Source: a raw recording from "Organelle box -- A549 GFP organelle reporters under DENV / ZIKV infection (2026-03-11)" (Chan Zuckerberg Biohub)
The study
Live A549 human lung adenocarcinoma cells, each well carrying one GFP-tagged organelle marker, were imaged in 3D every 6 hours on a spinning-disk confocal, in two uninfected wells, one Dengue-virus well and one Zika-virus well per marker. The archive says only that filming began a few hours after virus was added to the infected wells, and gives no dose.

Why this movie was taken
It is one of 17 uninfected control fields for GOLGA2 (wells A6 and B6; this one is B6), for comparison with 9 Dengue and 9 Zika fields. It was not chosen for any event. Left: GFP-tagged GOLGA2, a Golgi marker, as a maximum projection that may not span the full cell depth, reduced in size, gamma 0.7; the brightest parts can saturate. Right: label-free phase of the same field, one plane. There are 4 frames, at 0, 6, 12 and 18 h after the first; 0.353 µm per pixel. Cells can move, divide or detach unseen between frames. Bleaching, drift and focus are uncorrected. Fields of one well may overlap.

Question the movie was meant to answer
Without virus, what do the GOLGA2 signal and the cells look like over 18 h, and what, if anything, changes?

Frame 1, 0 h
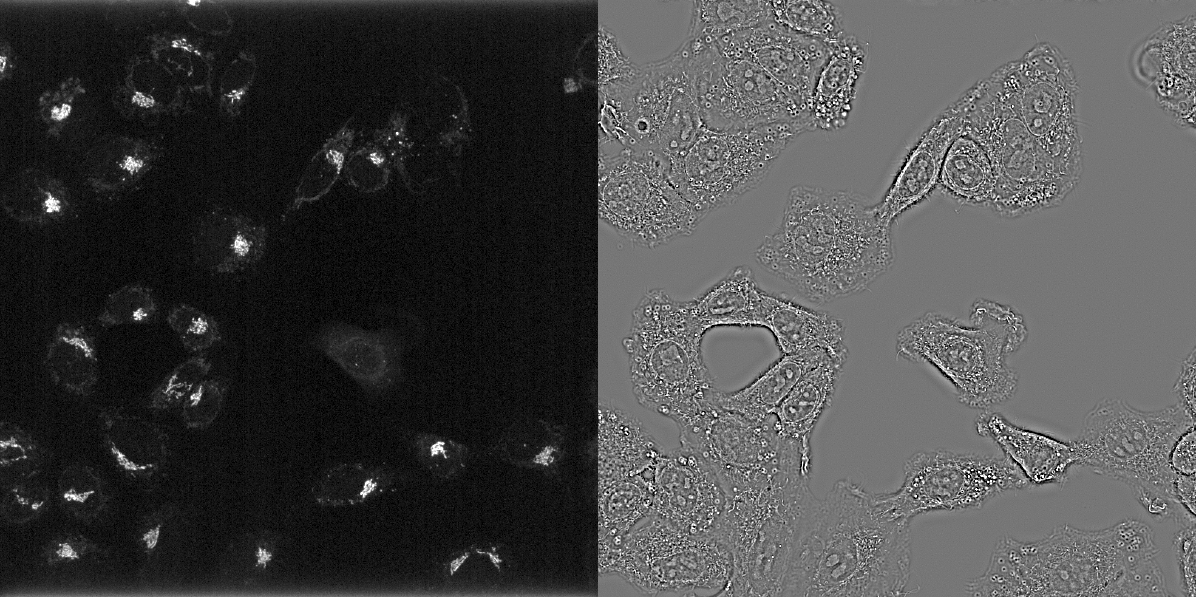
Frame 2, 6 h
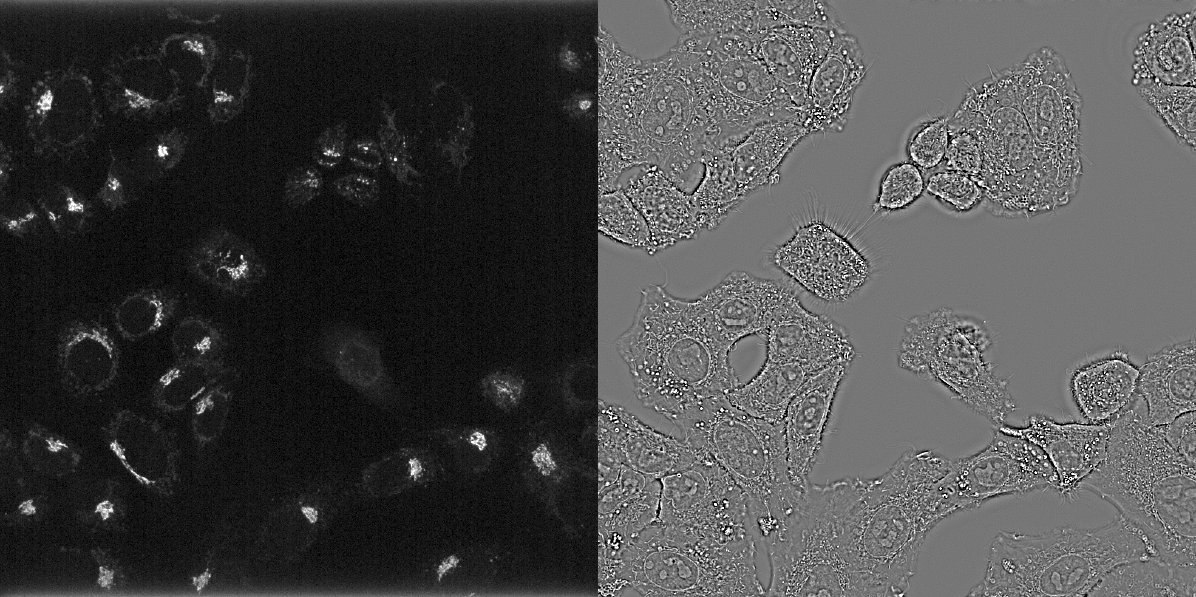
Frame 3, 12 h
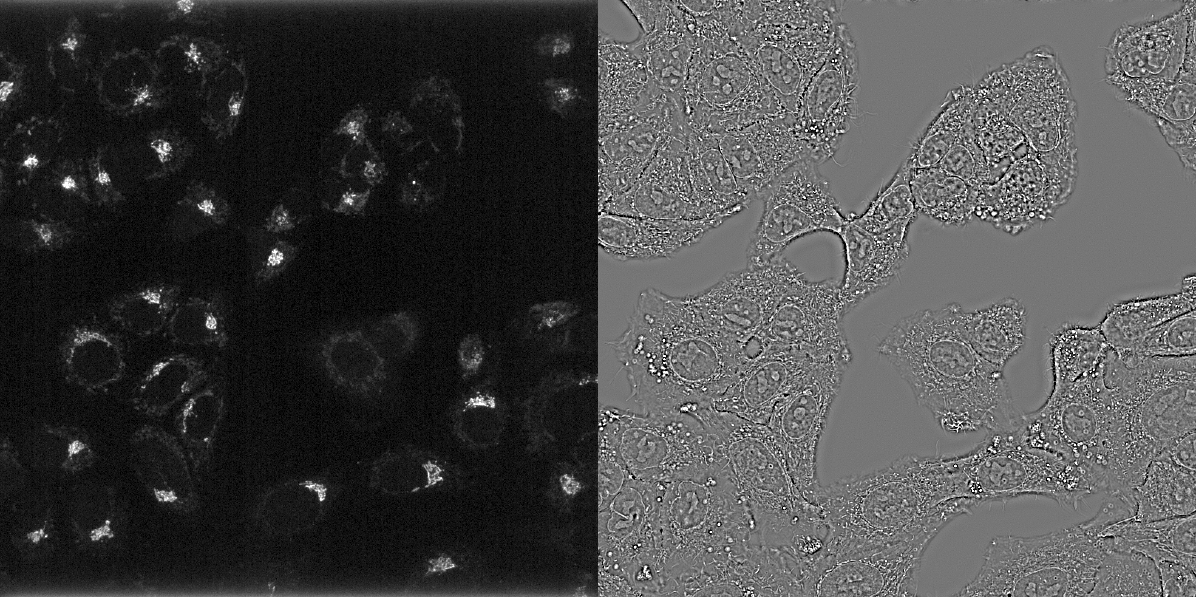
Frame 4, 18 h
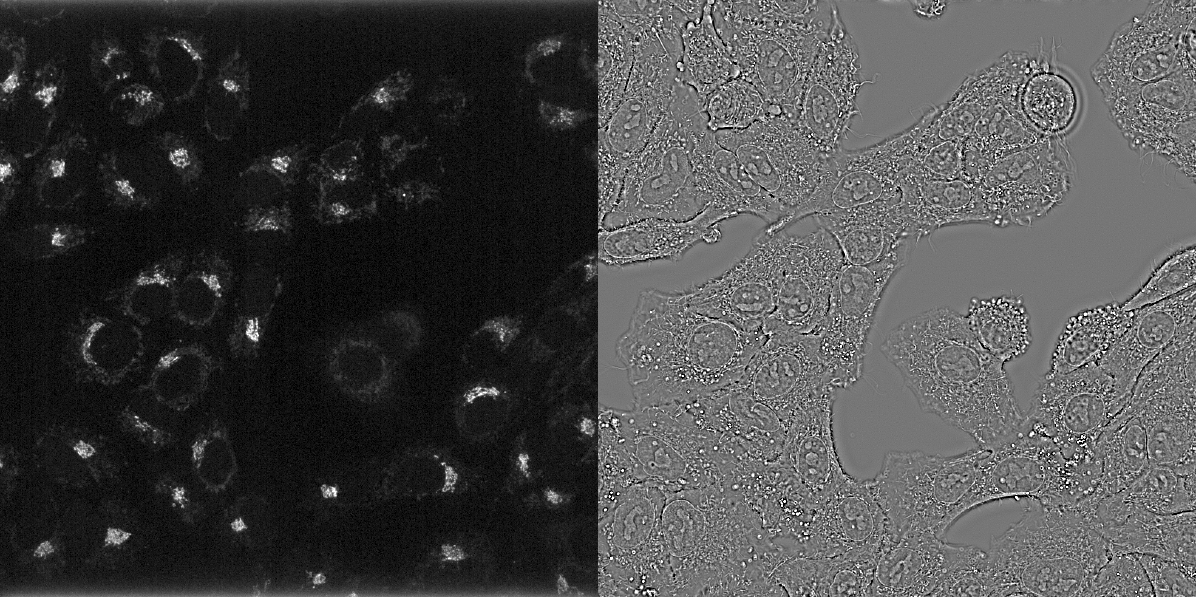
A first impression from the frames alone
Golgi that lie on or near the gap side at 0 h end up on the outer side of their nuclei after the gap seals. Frames: at 0 h the left cell's GOLGA2 arc is on the upper right of its nucleus and the top cell's knot is at its lower edge, both toward the central gap; the right cell's knot is more central. As the gap shrinks and seals, the left arc passes over the top to the far left. The top cell's Golgi moves above its nucleus, and the right cell's moves to the outer or upper-right side. Established knowledge: in several cell types the Golgi and centrosome turn toward a wound or leading edge. Inference: closing a free edge may remove this polarity cue and let the Golgi reorient toward the remaining outer edges. This would give the quarter-turn of the arc a cause beyond random nuclear rotation. Only about three cells are involved and their identities are inferred across 6 h gaps.

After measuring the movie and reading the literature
Golgi turn around nuclei beside a closing gap
In one small island of uninfected human lung cancer cells, three of the four cells tracked beside a closing hole ended with their Golgi on the side away from it and the fourth ended facing it; the turning began before the hole closed, and whether closure caused it was not tested.

The proposed cause could not be tested: four frames, 6 h apart, show one gap closing with four tracked border cells, and no closure series was measured in the five other movies.

A ring-shaped island of uninfected A549 cells closes a central hole over about 12 to 18 h. The first reader suggested that Golgi near the hole move to the outer side of their nuclei because closing removes a polarity cue.

The movement is partly there. Three of four tracked border cells end with the Golgi at least 148 deg from the gap direction, but only the left (59 to 148) and top (30 to 170) cells travel from the gap half to the far half. The upper-right cell began at a poorly defined 146. The mid-right cell, not listed by the reader, does the opposite, 58 to 10. About half of the left and top turns happen by 12 h, when a remnant of the gap is still open.

Nuclear texture in phase separates nuclear from Golgi movement. The top cell's nucleus shows no net turn (-8 deg) while its Golgi moves 137; in the left cell nucleus and Golgi turn together, 84 and 89 deg. The left cell's fits are weaker, but mostly beat mismatches involving that nucleus. Each route is seen in one cell. The projection could distort the 0 h angles of the top and upper-right cells; the top cell from 6 to 18 h (Golgi 96, nucleus 2) is firmer.

Does an open edge attract Golgi here? At 0 h only 2 of 27 edge cells in two fields face the nearest edge within 60 deg, against 9 expected (p = 0.003; without the island 1 of 21, p = 0.010). But neither field alone is significant, the bias is absent at 18 h, and cells were hand-picked. At two other open gaps, 2 of 6 cells face away, 3 are sideways and 1 faces the gap. That one is the top cell, which at 12 h points at the second gap; this favours the reader. Gap cells do not clearly turn more than six others (p = 0.11), one of which swings about 180 deg.

Ordinary Golgi repositioning in a moving group is the best reading (about 65%, inference). Cue loss and contact repulsion each keep about 15%.

No paper accompanies the record. The nearest opened paper maps Golgi at curved gap edges in MDCK; others cover Golgi turning in RPE1 and random angles in HeLa. What remains new is the separation of nuclear and Golgi turning in two neighbours. The search was limited.

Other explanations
1. Loss of the gap cue lets Golgi turn to remaining edges (first reader): about 15%. For: T at 12 h points at a second open gap (8 deg) and at 18 h lies 35 deg from its nearest edge; L ends toward its left outer side (by eye). Against: turning starts before sealing, MR reverses, edge cells at 0 h do not face edges.
2. Repulsion from the new contact or pull toward a new protrusion: about 15%. For: late turns of T and UR away from the seam. Against: MR; no contact, protrusion or centrosome marker.
3. Nuclear rotation carrying the Golgi: fits L; does not fit T unless its nucleus made a whole unseen turn or a half turn that the second-best fits (near 180 deg, NCC 0.53 against 0.81) would represent.
4. Identity or projection artefact: about 5%. Drift cancels because angles are relative to each nucleus. The maximum projection hides height, so at 0 h, when T is squeezed and UR's Golgi overlaps its nucleus, part of the apparent turn could be out-of-plane. T from 6 to 18 h and L throughout are less exposed. No averaging was used; 6 h sampling can hide reversals.

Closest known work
PMC12527913 (opened at Golgi passages), nearest: MDCK gap edges; Golgi mostly in front of the nucleus at convex edges and beside it at concave edges. Same: Golgi position at gap edges. Differs: the passages read compare edge shapes, not the same cells through sealing.
PMC8963884 (opened at passages): RPE1 nucleus-Golgi axis aligns with migration and is turned by local Cdc42 activation in about 3 h; cites reports of unaligned or rear Golgi. Differs: single cells, no gap.
PMC10629497 (opened at passages): HeLa; Golgi angles not different from random without a wound, including in doublets. Differs: no sealing gap followed.
PMC6373915 (abstract and passages): nuclear orientation and Golgi-relative position as separate polarity readouts in mouse fibroblasts. Differs: substrate wrinkles as the cue.
What is left as new: separating nuclear turn from Golgi turn in two neighbours at one closing gap.

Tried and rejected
I first judged by eye that the top and right cells at the second gap had Golgi on the far side. Measured, this is only partly right: right cell 143, top cell 83 (sideways), UR 73, T 8 (facing the gap). With the slit cells of uninfected1_1 (168, 107), 2 of 6 face away, 3 of 6 are sideways and 1 of 6 faces the gap, so I dropped that argument. The pooled 41-view edge test (-0.26, p = 0.02) mixed two time points of the same field; I replaced it with 0 h only. Per field at 0 h it is not significant (main without island p = 0.067; uninfected1_1 p = 0.081). No visibly front-polarised population was available as a positive control. Automatic holes in other movies were mostly smooth cytoplasm. The search on nuclear rotation gave nothing relevant and a last one was refused, so earlier reports of joint nucleus-Golgi rotation are not excluded.

